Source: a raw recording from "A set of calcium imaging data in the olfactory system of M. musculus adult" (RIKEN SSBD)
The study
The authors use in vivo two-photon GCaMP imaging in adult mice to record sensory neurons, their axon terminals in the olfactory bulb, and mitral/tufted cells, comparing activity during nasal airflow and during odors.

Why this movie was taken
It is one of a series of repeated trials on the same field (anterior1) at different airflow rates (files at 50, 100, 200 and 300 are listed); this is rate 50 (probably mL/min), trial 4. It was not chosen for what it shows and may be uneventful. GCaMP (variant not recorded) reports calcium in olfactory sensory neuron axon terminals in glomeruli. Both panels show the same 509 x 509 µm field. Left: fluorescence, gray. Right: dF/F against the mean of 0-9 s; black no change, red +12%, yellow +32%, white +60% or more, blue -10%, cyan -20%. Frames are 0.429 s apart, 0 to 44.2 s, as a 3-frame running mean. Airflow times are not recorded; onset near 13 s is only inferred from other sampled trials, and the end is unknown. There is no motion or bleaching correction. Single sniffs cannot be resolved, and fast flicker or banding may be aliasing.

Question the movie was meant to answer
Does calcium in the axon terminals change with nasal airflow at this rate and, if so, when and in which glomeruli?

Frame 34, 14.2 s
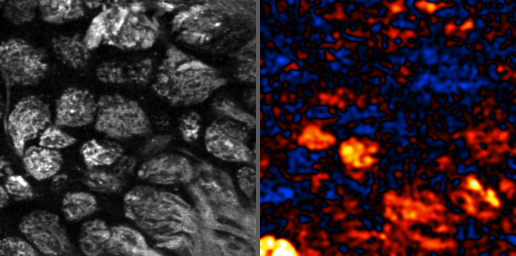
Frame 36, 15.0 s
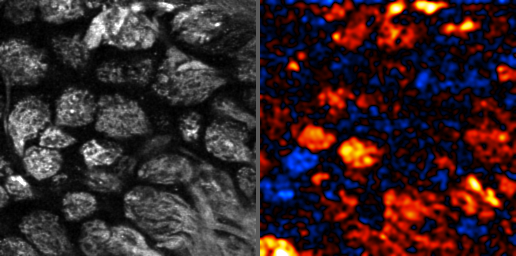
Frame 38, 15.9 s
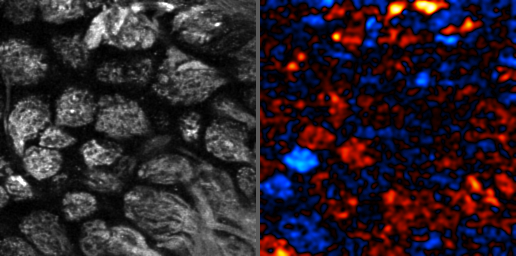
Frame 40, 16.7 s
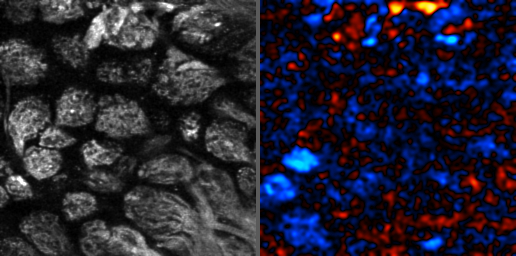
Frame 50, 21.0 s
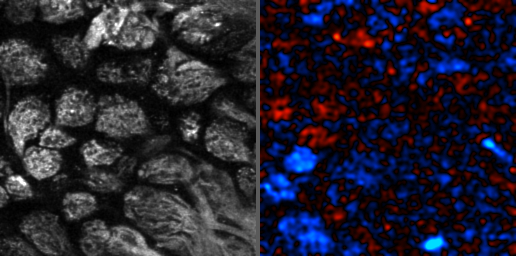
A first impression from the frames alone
Border-filling calcium suppression with no prior excitation, reaching its lowest point as neighbours' excitation ends. Seen: the bright round glomerulus is weakly dim at 14.2 s, clearly dim within its border by 15.0 s, deepest at 16.3-16.7 s (about 13-16% by the notes), and still dim at 26-27 s. It shows no rise first, while the wedge-shaped glomerulus touching it rises by about 20%. Known: sensory axon terminals carry GABA-B and D2 receptors that reduce calcium entry, and this inhibition is thought to act mainly within a glomerulus, so it would normally follow that glomerulus's own excitation. Inference: without its own excitation, the dimming suggests lower ongoing firing in the nose (ambient odor washed away, or disrupted breath-driven input) or inhibition arriving from other glomeruli. The notes report the same dimming in repeats and at higher rates.

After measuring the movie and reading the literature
Nasal airflow dims one glomerulus without exciting it
In all six recordings checked from one mouse, one bundle of smell-nerve endings lost calcium signal when nasal airflow was inferred to start, with no visible rise first, while the bundle touching it gained signal; the cause was not tested.

What was not tested comes first. There are no blockers, filtered air, nose recordings, breathing trace, calcium-independent channel or z-stack, so the cause is inference; airflow onset is itself inferred. What is seen concerns one field in one mouse.

Each glomerulus in the olfactory bulb gathers the endings of sensory neurons sharing one odorant receptor. Airflow alone is known to excite many. Here one round glomerulus loses calcium signal in 6 of 6 trials, and in none does a rise come first. In the main movie it falls 15.5% at 16.7 s against a baseline SD of 2.6%, about 3% of which is a field-wide sag. The fall fills the interior, weakens at the rim and is absent just outside. The touching wedge rises by 33%. Lateral shift is at most 0.09 px, and none of 400 same-sized patches matched.

The files are three-frame means. They cannot produce a drop lasting seconds, but could hide a single-frame rise under about 5%. The lower-left glomerulus shows a rise before its fall in 3 of 6 trials, so the test can find one.

Several measurements narrow the first reading. The lowest point coincides with the end of neighbours' excitation in 4 of 6 trials but not at 200 or 300. Suppression is deepest at 300 (-33%, against -10 to -16% at 50), yet each higher rate is a single trial, and the lower-left suppressed glomerulus does not deepen with rate. In 50_1 recovery is late, at about 38 s. At 300 fine texture changes more than in neighbours, so a small depth change there is possible. Two trials also had field or background drift.

I favour reduced firing of the matching neurons in the nose, about 55%. At rate 50 the suppression outlasts visible neighbours' excitation by seconds. The upper-left glomerulus, equally close to the wedge, is spared in the main movie, while two further away dim. Inhibition from other glomeruli, about 28%, remains open because excited glomeruli may lie outside the field. Published work calls that inhibition largely intraglomerular.

The source paper could not be opened; the file name suggests that this field is in its Figure 1D. In 2013 such decreases had not been observed in receptor terminals. PMC7335155, the nearest paper opened, mentions inhibitory odor responses in sensory glomeruli. What is left as new is a repeatable decrease to airflow itself, and only as far as the open papers I could read. I score it as a new case of a known kind.

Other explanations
1) Presynaptic inhibition from other glomeruli (GABA-B/D2), about 28%. For: excitation and this suppression both grow with rate, and the excited wedge touches it. Against: outlasts visible excitation at rate 50; an equally close glomerulus is spared; PMC7335155 describes this inhibition as largely intraglomerular. Not excluded: excitation persists at the top edge and could lie outside the field.
2) Its own excitation then inhibition, about 7%. Against: no rise in 6 of 6 trials. Sensitivity: the lower-left glomerulus shows a rise above 3 SD before its fall in 3 of 6 trials (2.5 SD in the main movie; not in 50_3 or 300_3). The files are 3-frame running means, so a single-frame rise under about 5%, or one cancelled by the fall, would be missed.
3) Focus shift, about 5%. Against: texture kept and scaled at 50-100 (r 0.97-0.99), shift at most 0.09 px, neighbours stable. For: at 200 and 300 r drops to 0.96 and 0.89 with texture scaled more than the mean (0.66 against 0.70; 0.56 against 0.64), so dimming there is uneven or a local depth change contributes.
4) Blood volume, pH, bleaching or drift, about 5%. Against: sharp border, some recovery, same place each trial. For: field-wide sag is about -12% late in 50_3, and background falls in 50_3 and 200_4 (0.0128 to 0.0112; 0.0138 to 0.0119); raw values there overstate the dip.

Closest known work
Nearest opened: PMC7335155 (passages read). Mouse OSN axon terminals and cell bodies; inhibitory responses were more easily detected in glomeruli than in cell bodies; GABA-B reduction largely intraglomerular. Same: decreases in OSN glomeruli. Differs: odors in constant 100 mL/min flow. Left as new: a repeatable decrease to the flow itself, in the glomeruli counted here.
PMC3578271 (passages read): odor-inhibited glomeruli, judged likely postsynaptic because such signals 'have never been observed' in receptor terminals as of 2013. Differs: dye in mixed neuropil, odor.
PMC13116878 (passages read): basal glomerular calcium depends on OSN spiking and airflow; a nostril plug lowers it; some glomeruli go slightly up or down under air or odor manipulations. Differs: slow ratio maps, no airflow pulse.
PMC6597857 (passages read): mitral and tufted cells can be suppressed by inhaling clean air. Differs: postsynaptic.
PMC12506969 (passages read): mice discriminate airflow rate; bulb inhibition involved.
Not opened: Iwata 2017; Inagaki 2020 and Xu 2020 (both in PMC7335155's reference list); Wu 2017 on airflow in the bulb. Attempts at a guessed PMC id for Xu and at Wu failed.

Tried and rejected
- Lateral movement as the cause: at most 0.09 px in 6 of 6 trials.
- Chance dimming: 0 of 400 same-size discs matched.
- A visible initial rise: none in 6 of 6 trials.
- Display, averaging or excerpting as the source: traces come from the gray panel, not the color map, over all 104 frames. The 3-frame running mean can smear onset by about one frame and hide a brief rise, but cannot create a drop lasting seconds. The gray panel is gamma-coded and lightly smoothed 8-bit video with unknown black level, so percentages are approximate.
- Tie to the end of neighbours' excitation: fails in 2 of 6 trials.
- Uniqueness: rejected. A small left glomerulus and a lower-left one also dim in 6 of 6 trials; more patches appear at 200-300. The small left one has about 10% clipped pixels, so its size is uncertain.
- Rate grading as a group property: rejected.
- Not tested: 50_2 and 200_1 (five-movie limit).

